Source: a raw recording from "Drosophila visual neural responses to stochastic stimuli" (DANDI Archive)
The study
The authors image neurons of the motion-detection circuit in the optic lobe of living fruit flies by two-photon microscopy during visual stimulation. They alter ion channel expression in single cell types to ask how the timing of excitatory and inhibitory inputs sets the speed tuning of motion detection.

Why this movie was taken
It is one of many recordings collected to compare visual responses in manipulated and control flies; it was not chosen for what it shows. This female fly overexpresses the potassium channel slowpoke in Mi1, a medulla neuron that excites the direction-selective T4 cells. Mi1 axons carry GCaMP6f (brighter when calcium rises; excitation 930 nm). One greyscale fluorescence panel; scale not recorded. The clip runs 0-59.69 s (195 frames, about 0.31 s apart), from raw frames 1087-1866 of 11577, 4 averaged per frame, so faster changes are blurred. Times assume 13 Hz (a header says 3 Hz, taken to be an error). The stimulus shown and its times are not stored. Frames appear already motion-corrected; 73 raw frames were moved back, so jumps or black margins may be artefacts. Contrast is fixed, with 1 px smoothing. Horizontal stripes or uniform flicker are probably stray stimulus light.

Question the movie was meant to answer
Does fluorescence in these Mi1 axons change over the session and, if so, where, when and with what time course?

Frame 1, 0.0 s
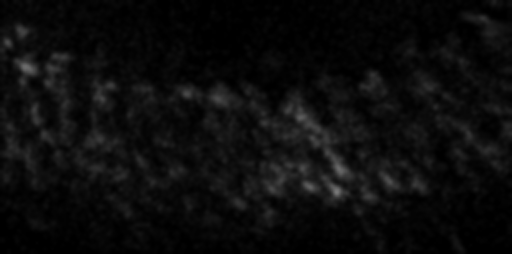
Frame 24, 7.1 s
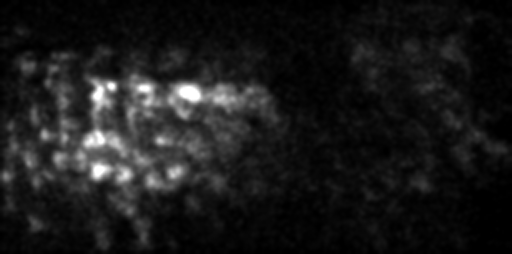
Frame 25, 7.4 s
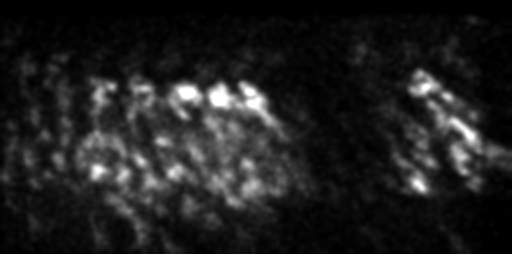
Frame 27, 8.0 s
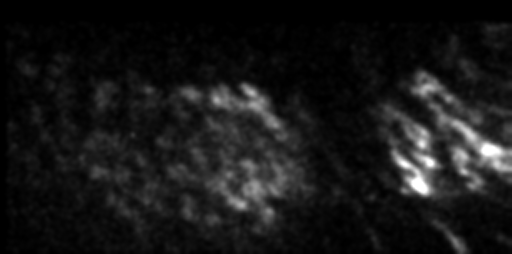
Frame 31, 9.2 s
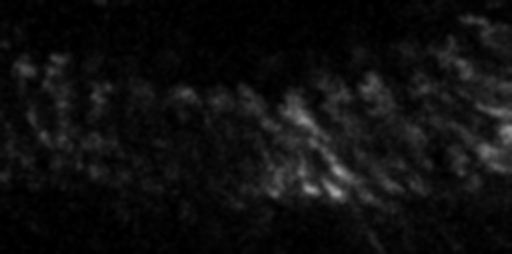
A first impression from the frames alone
A slow, weaker drift of calcium through gap and slanted columns recurs about every 9 s, alongside the fast waves. Seen: at 0.0 s a gap process stands out, at 1.5 s nearer slanted axons, and at 3.4 s strands in the far corner. The same order recurs from 9.2 s (gap) to 11.4-13 s (slanted), and from 17.5-18.5 s (gap) to 20-22 s (farther slanted). Each passage takes 2-4 s, while upright columns are recruited about 0.15-0.18 s apart. The notes treat these as separate weak episodes. Inference: one edge may cross these columns at lower angular speed or contrast, as near the side of a flat display. Alternatively, columns dimmed below their starting level during the fast wave may rebound. The start at 0.0 s could be the tail of an earlier wave outside the clip.

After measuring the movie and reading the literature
One slow activity sweep, not a repeating drift
In one fly's visual neurons, a weak band of activity crept in order across about half the imaged columns once in three claimed times, over about two seconds; its cause is untested but is most likely something on the unrecorded visual display.

The tests that would settle the cause, a stimulus log, the screen geometry and a kymograph of all raw frames, could not be run. What follows separates what is seen from what is guessed.

Mi1 neurons form a map of visual space, so a feature moving on a screen should light neighbouring columns in order. Strong fast waves do this in the upright columns (222, 320 and -256 px/s). The first reader proposed a second, weaker, slower drift through the gap and slanted columns about every 9 s.

Of three claimed passages, one is clear. From about 18 to 20 s activity moves from the gap through the slanted columns to the far corner at 86-119 px/s, whatever shear or window is used. Order correlates with position at 0.90 over 151 tiles and no column-shifted null of 500 matched it. The passage at 0-3 s has the same order but is close to noise and would not survive correction for the windows scanned. The passage at 9-13 s counts against the claim: gap and upright columns rise together, other slanted columns follow as a separate plateau, and order is absent (rho -0.14, p = 0.63). The gap event at 26 s runs the other way. Gap brightening recurs at 9.5, 18.2 and 26.5 s; the outward drift does not. Two later windows are also ordered outward, with shorter spans and in another activity regime.

Could processing have produced it? Averaging four raw frames blurs times to about 0.3 s, which limits fast-wave speeds but not a two-second sweep. Registration left almost no blank pixels in the relevant tissue. The clip's start cuts into the first passage. Choosing windows by eye favours order, which is why all windows were scanned.

The cause is untested. I favour a visual feature of lower effective speed or contrast, or a second feature, because contours follow columns, responses are broad and weak and order reverses at other times. I withdraw an earlier point: the fast wave does not slow gradually at the border; the gap responds after a jump of about 1.3 s. This leaves more room for rebound, since gap columns dim by half during all three fast waves. Yet dip size did not significantly predict the rise in any of three events, one being borderline.

None of five other movies showed a clear case, which is weak evidence. The nearest paper opened, PMC13211874, already describes Mi1 light responses and their suppression. The source paper could not be opened. An ordinary retinotopic response, clear once, over-read as a rhythm, is the most likely verdict.

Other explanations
1. Rebound after suppression (about 0.2, raised because of the jump). For: gap columns fall by 50-60% during 3 of 3 fast waves and then brighten, peaking about 1.3-1.9 s after the wave reaches the border. Against: across slanted bins dip does not significantly predict rise in any of 3 events (rho 0.11, -0.05, 0.44; p = 0.67, 0.84, 0.07), though n is small and the third is borderline; u=390-440 dips only slightly and rises 2.4-2.8x in C; after C the five upright ROIs stay at or below 0.23x. Counter-evidence to that last point: in B all five upright ROIs do rise (0.9-3.3x), so a general rebound or a brief stimulus is possible there. Does not by itself predict column order.
2. Movement or registration artefact (about 0.07). For: frame shifts at 23, 53-55, 62 and 83, one of them (62) inside C. Against: in frames 57-74 the right-hand tissue has no more than 1% blank pixels, landmarks stay put, order holds if analysis starts later.
3. Separate stimulus events read as one drift: about 0.8 for B; lower for C.
4. Retinal movement or internally generated wave: about 0.05; no direct evidence.

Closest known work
Nearest opened: PMC13211874 (passages): GCaMP6f imaging of Mi1; transient plus plateau response to light onset; C2 feedback inhibition lowers gain and sharpens timing, and wide-field C2 may supply surround. Same: cell, sensor, ON drive, suppression. Differs: no slow sweep across columns in the passages read. Left as new: only one ordered, slow, weak sweep in one fly, probably stimulus-driven.
PMC6823504 (passages): Mi1 at about 13 Hz, panoramic screen; ArcLight and iGluSnFR with full-field flicker, no sweep.
PMC10103069 (passages): retinal muscles shift receptive fields; LC14, no Mi1 sweep.
PMC8371135, PMC6079023: search abstracts only, not opened.

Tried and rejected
Recurrence every 9 s: B unordered, 26 s event inward, later ordered windows not at 9 s spacing. My own earlier reading that the fast wave slows gradually at the border: withdrawn, a window-truncation effect. My statement that dimmed upright columns do not rebound: holds after C, not in B. Dark-corner signal as stimulus clock: before 26.8 s it rises with delays between corners, so probably scattered fluorescence. Naive correlation as proof for A: quiet windows give -0.41 and -0.70. Could not be run: kymograph of all 11577 raw frames, stimulus log, screen geometry.

